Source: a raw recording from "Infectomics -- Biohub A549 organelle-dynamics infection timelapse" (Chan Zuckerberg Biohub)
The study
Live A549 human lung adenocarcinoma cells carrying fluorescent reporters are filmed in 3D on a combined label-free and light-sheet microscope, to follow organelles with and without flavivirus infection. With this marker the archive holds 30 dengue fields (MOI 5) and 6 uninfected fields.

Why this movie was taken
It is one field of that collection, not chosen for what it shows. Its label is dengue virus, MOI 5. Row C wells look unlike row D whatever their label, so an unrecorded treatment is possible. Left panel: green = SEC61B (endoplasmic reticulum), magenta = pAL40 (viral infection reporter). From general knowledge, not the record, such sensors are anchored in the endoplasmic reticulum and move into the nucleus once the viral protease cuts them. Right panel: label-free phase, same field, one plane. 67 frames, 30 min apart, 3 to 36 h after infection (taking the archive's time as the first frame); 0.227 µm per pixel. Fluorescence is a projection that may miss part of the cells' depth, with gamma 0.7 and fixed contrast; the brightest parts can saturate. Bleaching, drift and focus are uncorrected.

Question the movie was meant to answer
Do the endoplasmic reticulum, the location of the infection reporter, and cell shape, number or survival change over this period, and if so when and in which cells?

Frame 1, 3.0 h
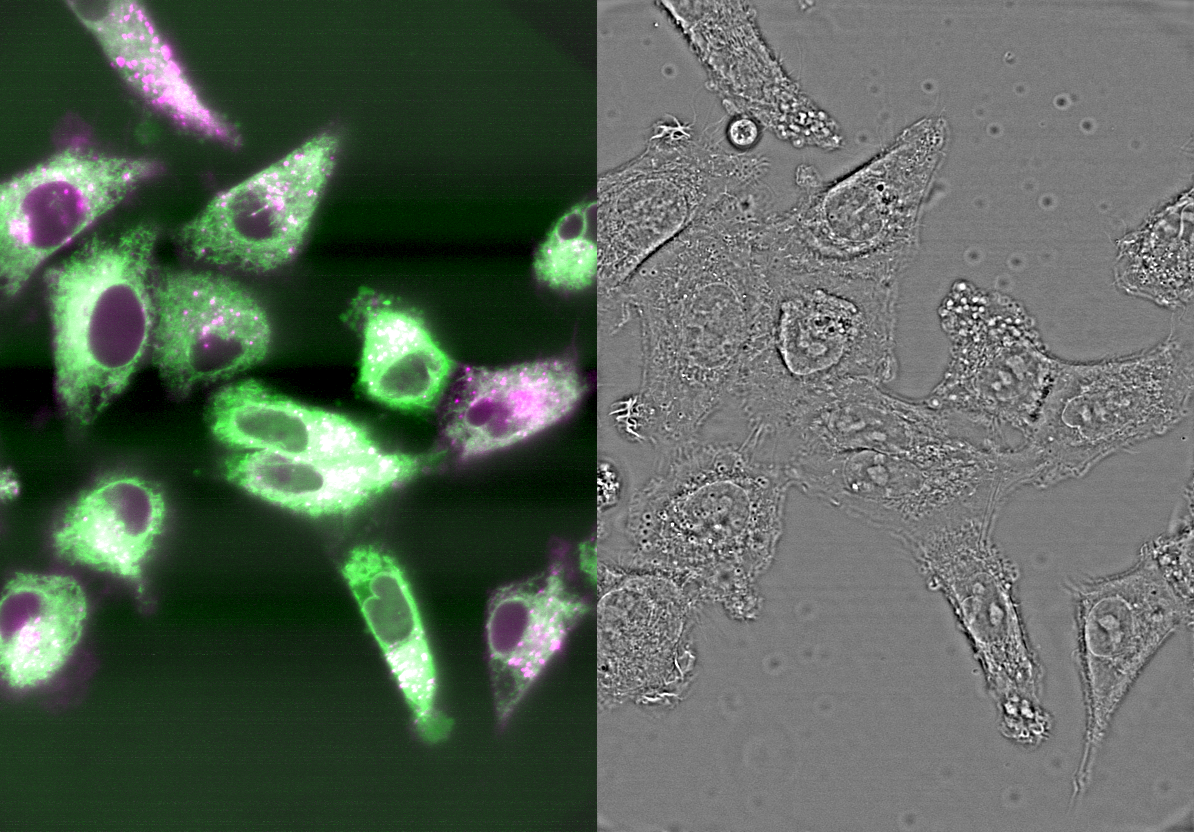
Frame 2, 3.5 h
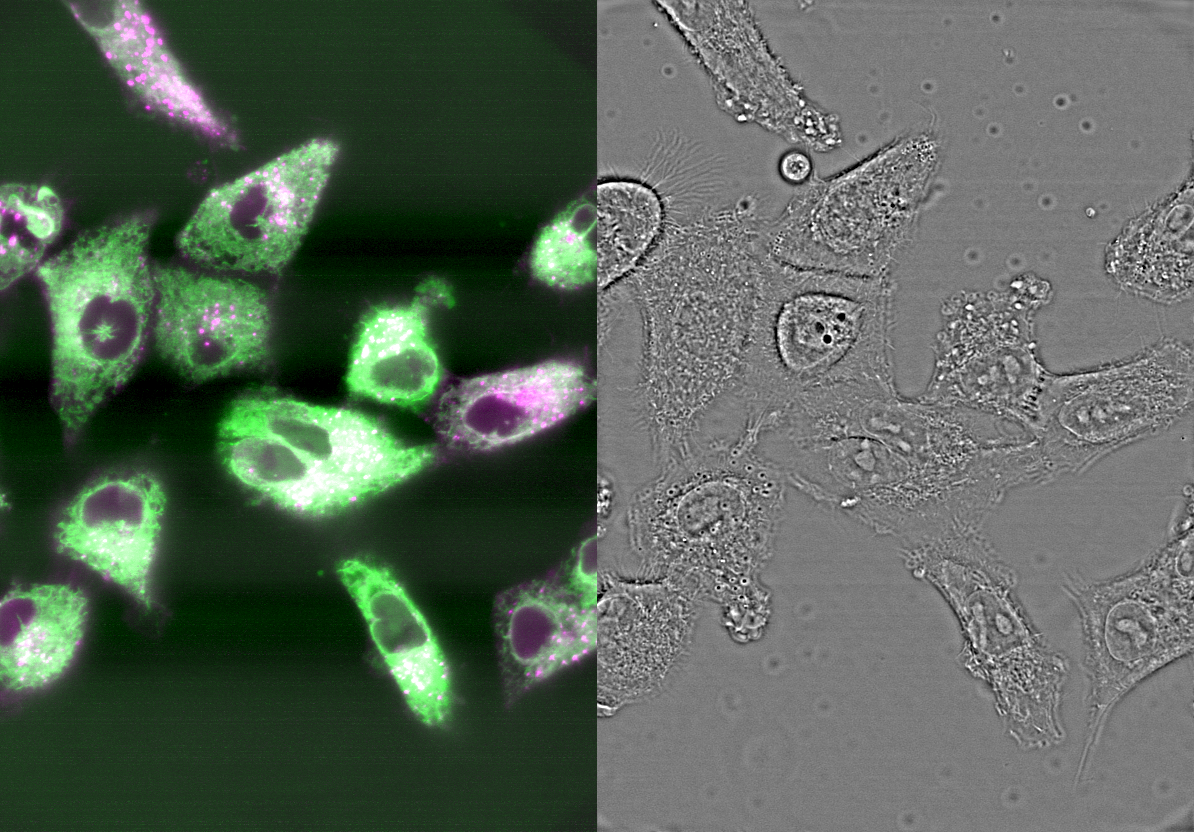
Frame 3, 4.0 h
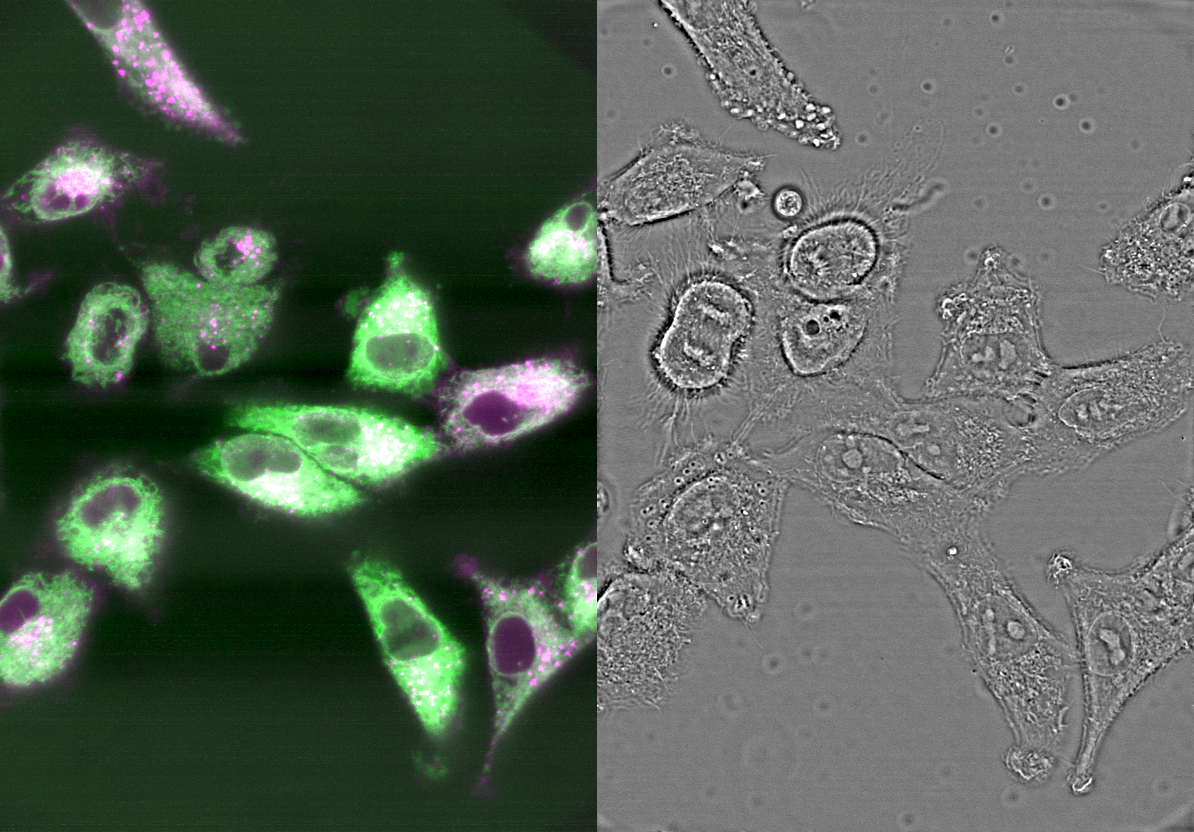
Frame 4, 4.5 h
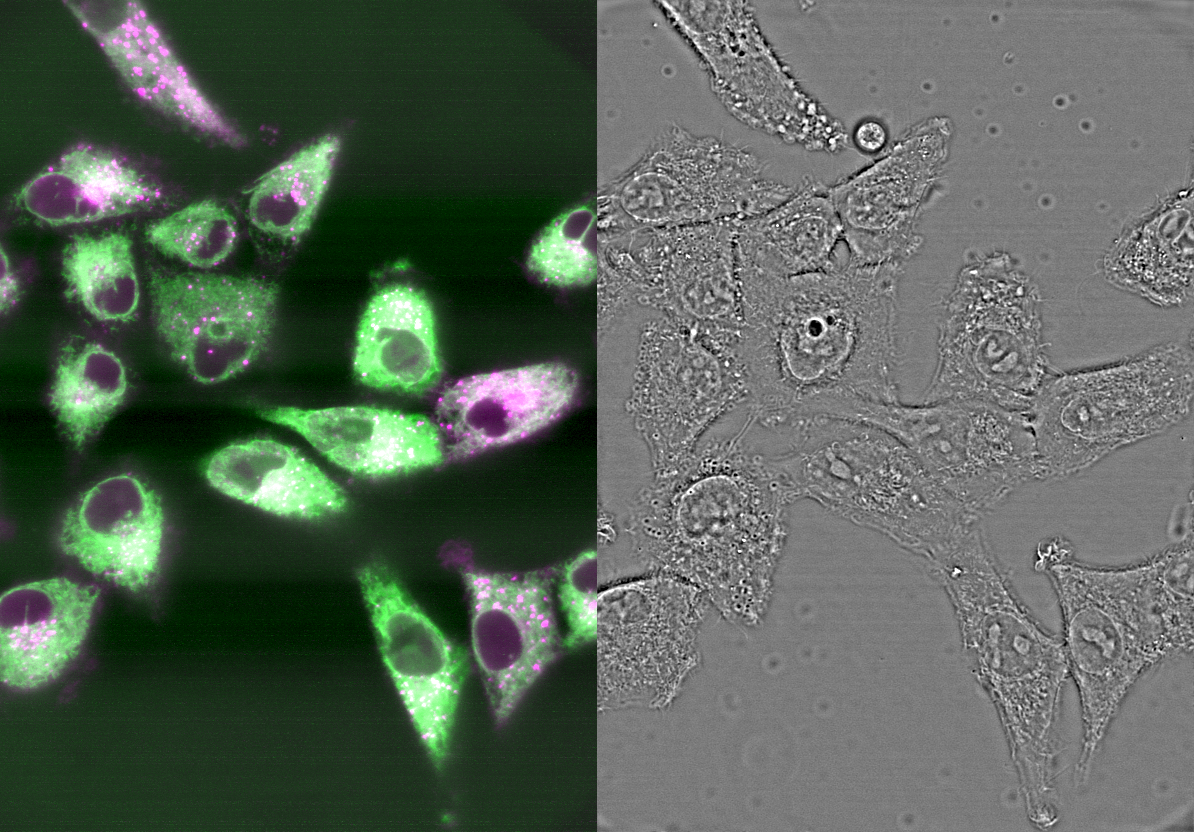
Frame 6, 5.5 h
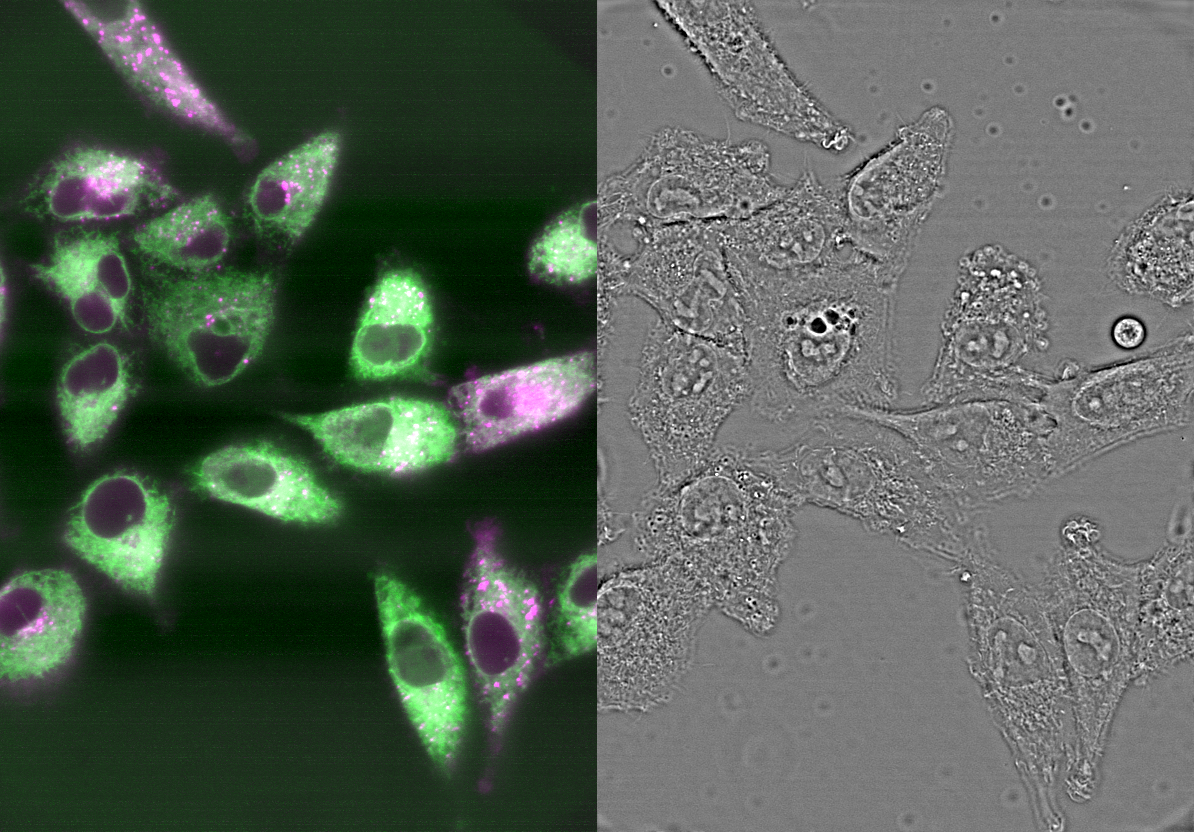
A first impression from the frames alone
The protease reporter stays silent for 36 h in a field labelled dengue MOI 5. Seen: pAL40 remains cytoplasmic in every followed cell. Two pAL40-rich cells divide (by 13.0 and 15.5 h), and their daughters rebuild dark nuclei. From the earlier comparison notes: row D dengue cells showed nuclear reporter by about 10 h, while another row C dengue field did not. Inference: row C is protected by an unrecorded treatment, received little infectious virus, or is mislabelled. If it was treated, this would be an antiviral phenotype that still permits division.

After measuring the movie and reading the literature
Infection reporter stays silent in this dengue-labelled well
In a well labelled as dengue-infected, none of the 18 cell nuclei scored in mid-movie had gathered the infection reporter, against 38 of 41 in two other dengue-labelled wells, so the cells here were probably not productively infected, for a reason the recordings cannot show.

What cannot be tested comes first. There is no viral stain, plate map, raw stack or usable uninfected row C field, so the cause of the silence below is open.

The reporter is tethered to the endoplasmic reticulum and, from general knowledge and the published FlavER design, moves to the nucleus when the dengue protease cuts it. In C4, labelled dengue MOI 5, it does not. With sampling confined to cells, 0 of 18 tracked nuclei in frames 25-45 and 0 of 7 in frames 47-67 have more reporter in the nucleus than around it. The same code finds 18/20 and 14/14 in D3, and 20/21 and 11/12 in D4, so it detects the event. The claim covers scorable nuclei only: in frame 50 I see roughly 16, all dark, and about 8 cells too blurred, dim or rounded to judge. The two reporter-rich cells divide at 12.5-13.0 h and 15.0-15.5 h and their daughters re-form dark nuclei; one daughter is followed to 36 h.

C3 is silent as well (0/6), and so is D2 (0/24), whose dengue label the archive caption doubts. The C2 field was nearly empty.

Is the sensor simply failing? Condensation of SEC61B near the nucleus, which needs no cleavage, gives a second reading: 1.59 in C4 against 3.71 in D3 and 2.28 in D4, and the three silent D3/D4 tracks are low. This is not clean: C3 (1.83) overlaps D4, D3 and D4 start near 2.0, and the late D4 index falls back. It supports, but does not prove, absence of infection. I put no productive infection in the scored cells at about 85%.

Little infectious virus or a wrong label is the simplest cause (about 45%). An unrecorded treatment is next (about 30%): cell-free green background is two to four times higher in all three row C fields than in row D, and C4 loses cover and blebs late while D2 fills in. Medium, plate position or illumination could do the same, and cover also falls in infected D3. 'Protected' is not established; the first reader listed these options, and the movies cannot choose.

A projection artefact is unlikely: blur would add nuclear signal or hide cells, not darken sharp nuclei, and the same projection shows translocation in D3 and D4.

FlavER already reported translocation from about 8 h in infected cells and none in mock; the record already warns about row C. What remains is quality control: C3 and C4 should not be pooled with D3 and D4 as infected until the plate map or a viral stain settles it.

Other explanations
1. Wrong label or little infectious virus (about 45%). For: N/C and ER index match silent D2. Against the simplest form: C4 fluorescent cell cover falls 0.34 to 0.28 while D2 rises 0.40 to 0.56; C4 shows late rounding and blebbing, D2 fills in.
2. Unrecorded treatment of row C (about 30%). For: cell-free green background in frame 1 is 98, 84, 76 in C4, C3, C2 against 34, 24, 36 in D2, D3, D4 (1000 = full scale), persisting to frame 67 (59, 49, 47 against 23, 21, 14); late damage in C4. Against: no plate map or compound; illumination, plate position or medium would do the same; red background shows no clean split; cells still divide.
3. Infected but sensor not cleaved (about 5%). Against: same early cytoplasmic pAL40 or more (medians 299 in C4, 216 and 210 in D3, D4); ER sign missing in C4.
4. Infection weak, or beginning after 36 h (about 7%). Against: N/C does not rise. Not excluded: late C4 deaths could be viral.
5. Measurement, projection or display artefact (<3%). The projection may miss depth and blur nuclei, which would add false nuclear signal or hide cells (about 8 unscored in frame 50), not empty 18 sharp nuclei. Same projection and contrast show translocation in D3/D4. Bleaching acts on nucleus and cytoplasm alike. No averaging was used, and all 67 frames are present.

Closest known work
Nearest, opened at passages: PMC9640912 (FlavER). Same: ER-anchored, protease-released nuclear reporter with an ER marker in live dengue infection; translocation from about 8 h, half maximal about 14 h, no nuclear rise in mock. D3/D4 and silent C4 fit those two patterns. Differs: U2OS cells, KDEL marker, known mock. Left as new: only that this archive's C3 and C4 fields behave like mock despite their label, a quality-control fact.
PMC11271582 (JNJ-A07, opened at passages): an NS4B inhibitor blocks formation of replication organelles; shows that a drug could do this, but nothing links it to these wells.
PMC5697845 (DENPADS, abstract only): protease-released nuclear Cre in BHK-21 cells.
PMC10033419 (JNJ-1802, abstract only): dengue inhibitor.

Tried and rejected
Six C4 readings above 1 looked like early responders; the ring had left the cell, and with confined rings C4 has 0/267. One such reading remains in C3 (1.09) and four in one D2 cell (frames 3-9). The purple nuclear tint as partial cleavage: present at 3 h in all scorable wells and not rising in C4. C2 as row-matched control: nearly empty. Nuclear solidity: no separation of wells. Cell cover is a weak growth measure: it falls in D3 too (0.53 to 0.37) and depends on brightness. Deaths and division rates were not counted in any well. An every-frame version of the tracking run returned no output and was repeated on odd frames.

